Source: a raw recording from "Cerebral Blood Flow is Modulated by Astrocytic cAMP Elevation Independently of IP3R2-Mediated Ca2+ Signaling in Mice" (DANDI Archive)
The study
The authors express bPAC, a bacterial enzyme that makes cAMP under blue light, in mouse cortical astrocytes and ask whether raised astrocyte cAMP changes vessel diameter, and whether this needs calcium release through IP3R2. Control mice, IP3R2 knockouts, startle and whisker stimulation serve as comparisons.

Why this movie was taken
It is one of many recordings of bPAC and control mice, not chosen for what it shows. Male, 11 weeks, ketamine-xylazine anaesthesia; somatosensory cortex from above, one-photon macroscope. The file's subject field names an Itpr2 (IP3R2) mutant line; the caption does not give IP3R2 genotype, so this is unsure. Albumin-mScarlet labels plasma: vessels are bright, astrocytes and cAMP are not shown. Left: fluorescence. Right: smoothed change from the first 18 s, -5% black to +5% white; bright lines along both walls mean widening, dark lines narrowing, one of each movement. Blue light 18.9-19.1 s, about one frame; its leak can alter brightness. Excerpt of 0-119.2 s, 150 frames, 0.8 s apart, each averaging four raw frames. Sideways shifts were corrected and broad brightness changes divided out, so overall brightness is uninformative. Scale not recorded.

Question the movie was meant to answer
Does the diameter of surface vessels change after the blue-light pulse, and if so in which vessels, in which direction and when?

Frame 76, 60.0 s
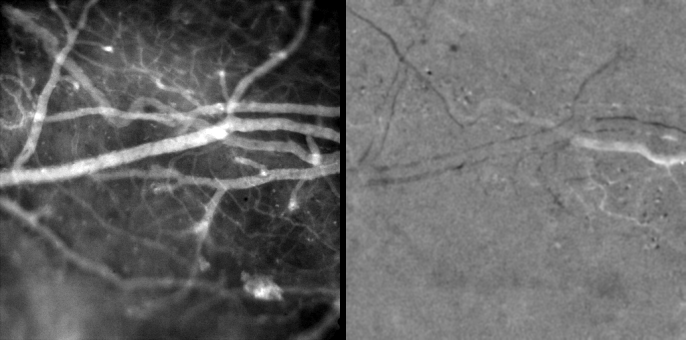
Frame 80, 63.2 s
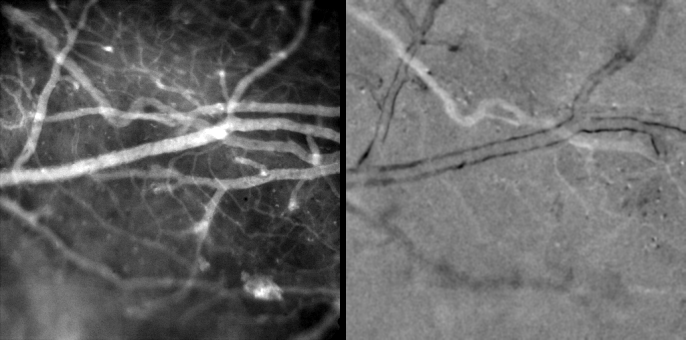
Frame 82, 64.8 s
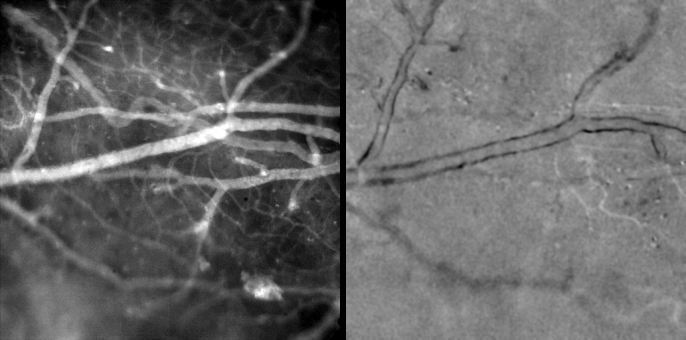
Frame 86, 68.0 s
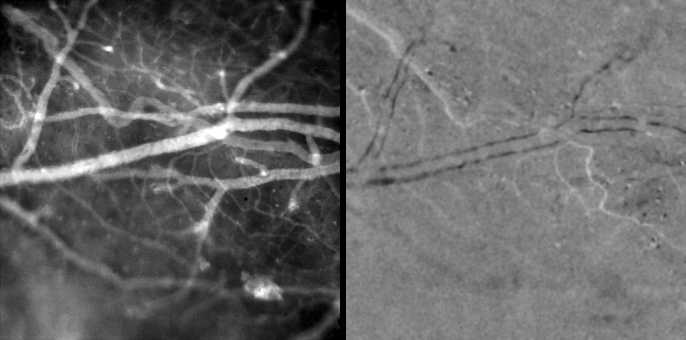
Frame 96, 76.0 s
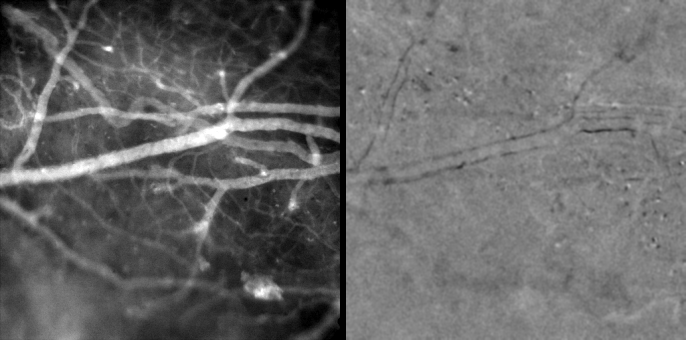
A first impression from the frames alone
Arterial narrowing builds in two steps, with a sudden second step shared by the whole tree. Seen: paired dark wall lines appear at 54.4 s (about 2%), weaken by 59.2 s, then deepen abruptly. My notes put the change at about 2% to 5% within two frames near 62.4-63.2 s, reaching about 6% at 64.8 s. Trunk, branches and blurred vessel change together, and the parenchyma becomes mottled at the same moment. Inference: a gradual astrocyte signal need not produce a sudden, tree-wide step about 43 s after a brief pulse. A second event may have been added to a slower constriction, such as an arousal or noradrenergic burst, a blood-pressure or CO2 change, or a conducted smooth-muscle depolarisation. Alternatively, slow astrocyte calcium or vasoconstrictor build-up may have crossed a threshold in smooth muscle. The movie cannot choose between these.

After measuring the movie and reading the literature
Surface arteries briefly squeeze together late after light
About 43 seconds after a brief light pulse, all nine measured stretches of one surface artery tree in an anaesthetised mouse narrowed together by roughly 3-5% within two to three seconds and mostly re-widened soon after, but the same tree made other fast shared changes, one of them before any light, so a link to the light is not shown.

What could not be tested comes first: there is no light-free recording, repeated pulse, physiology or usable control vessel in these files, so the cause of the narrowing and its link to light are open.

The narrowing itself is real. The probable arterial tree widened to +3.2% at 28.8 s and then dropped twice: by 3.0% from 52.0 s and by 4.55% from 61.6 s, each within 2.4 s and each in 9 of 9 segments. The narrowest point was -7.2% at 64.8 s. Segments reached half of each drop within 0.4 s of one another, below the 0.8 s frame interval. Image shift and fine-structure sharpness did not jump, and vessels outside the tree barely changed. The amplitude depends on how the edge is defined, 2.6-4.6%, but the time does not. Four-frame averaging blurs such an event rather than making it.

The reader's description needs three corrections. The first drop was also abrupt. The second was a dip, largely reversed by 68.8 s. The mottling is clear in only two of four boxes.

Is this a special event added to a slower constriction? The same field with a 1 s pulse shows five tree-wide drops, each in 9 of 9 segments, one at 12.0 s before any light. Over both movies there is one drop in 38 s before light and six in 201 s after it, similar rates but with a single early event. This favours an unsteady tree. Against it, the second drop is the largest of all; traces randomised from its own movie rarely match it (0.7-3.0%), though those from the other movie do so in 11-12%. The two other measurable bPAC fields have no such drops, so the behaviour belongs to one field so far. The same field's other movie also drops at 60.8 s, which a light-timed event would do and chance would do about one time in ten (inference).

The best account (inference, about 65%) is a transient of arterial tone or pressure, spontaneous or from an arousal, breathing or blood-pressure event, on a slow change from dilation to mild narrowing. A delayed response to light remains at about 18%.

The source paper could not be found, so whether it plots this is unverified. The nearest paper opened describes pial arterioles constricting within seconds on waking (PMC7758068); microarousal constriction (PMC9941497) and arterial oscillations under anaesthesia (PMC12285523) are also known. Blue light alone dilates arterioles under ketamine-xylazine (PMC5290324), a caution for the early widening. What remains new is a small case, in one field.

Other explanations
1. Late light-evoked constriction (cAMP or threshold in smooth muscle), about 18%. For: both movies of this field are wide at 20-40 s, narrower after 60-70 s, and each has a drop near 61 s. Against: 5 drops in the other movie, one pre-light; 0 of 2 other measurable bPAC fields show it. No light-free run or usable control exists here, so it is untested rather than refuted. 2. Arousal/noradrenaline, blood pressure or breathing/CO2 event: a specific form of the best explanation, perhaps half of it. For: synchrony, whole tree. Against: no physiology recorded. 3. Flow or haematocrit change: right vein segment brightened to +2.8% at 60.8 s (baseline sd 0.49), just before the second drop. Against: no consistent lag relation in the two movies. About 10%. 4. Conducted depolarisation: not separable; spread of at most 0.4 s against 0.8 s frames. 5. Focus, registration, projection or brightness artefact: under 5% as main cause; the exact amplitude does depend on the edge rule.

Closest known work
Nearest: PMC7758068 (opened passages): pial arterioles constrict to baseline within a few seconds on waking from REM. Same: abrupt constriction, similar time scale. Differs: larger, natural sleep with state recorded. PMC9941497 (opened passages): arterial constriction at microarousals and slow large oscillations in NREM; natural sleep, no astrocyte stimulation. PMC12285523 (opened passages): 0.06-0.2 Hz arterial oscillations in anaesthetised mice, related to neuronal activity; blood volume, not diameter. PMC10487464 (opened passages): Optoα1AR astrocytes and Alb-mScarlet macroscopy; arterioles identified by dynamic diameter fluctuations, modest dilation; no late synchronous constriction in the passages seen. PMC5290324 (opened passages): blue light dilates arterioles in naive ketamine-xylazine mice; relevant to the early widening only. Left as new: only that such shared dips occur in this one anaesthetised field, with timing near 61 s in 2 of 2 movies.

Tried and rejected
Focus, shift and splice tests: negative. Travelling constriction: no consistent order, spread below one frame. Vein surge as trigger: lags inconsistent between movies. Control mouse: first segments failed (median correlation 0.007); redrawn ones tested with an injected 4.5% narrowing, 3 usable, and their combined 61.6 s drop is at noise level, so no conclusion is drawn from the control. My earlier statement that no other movie repeated the timing is withdrawn: the same field does have a drop at 60.8 s.

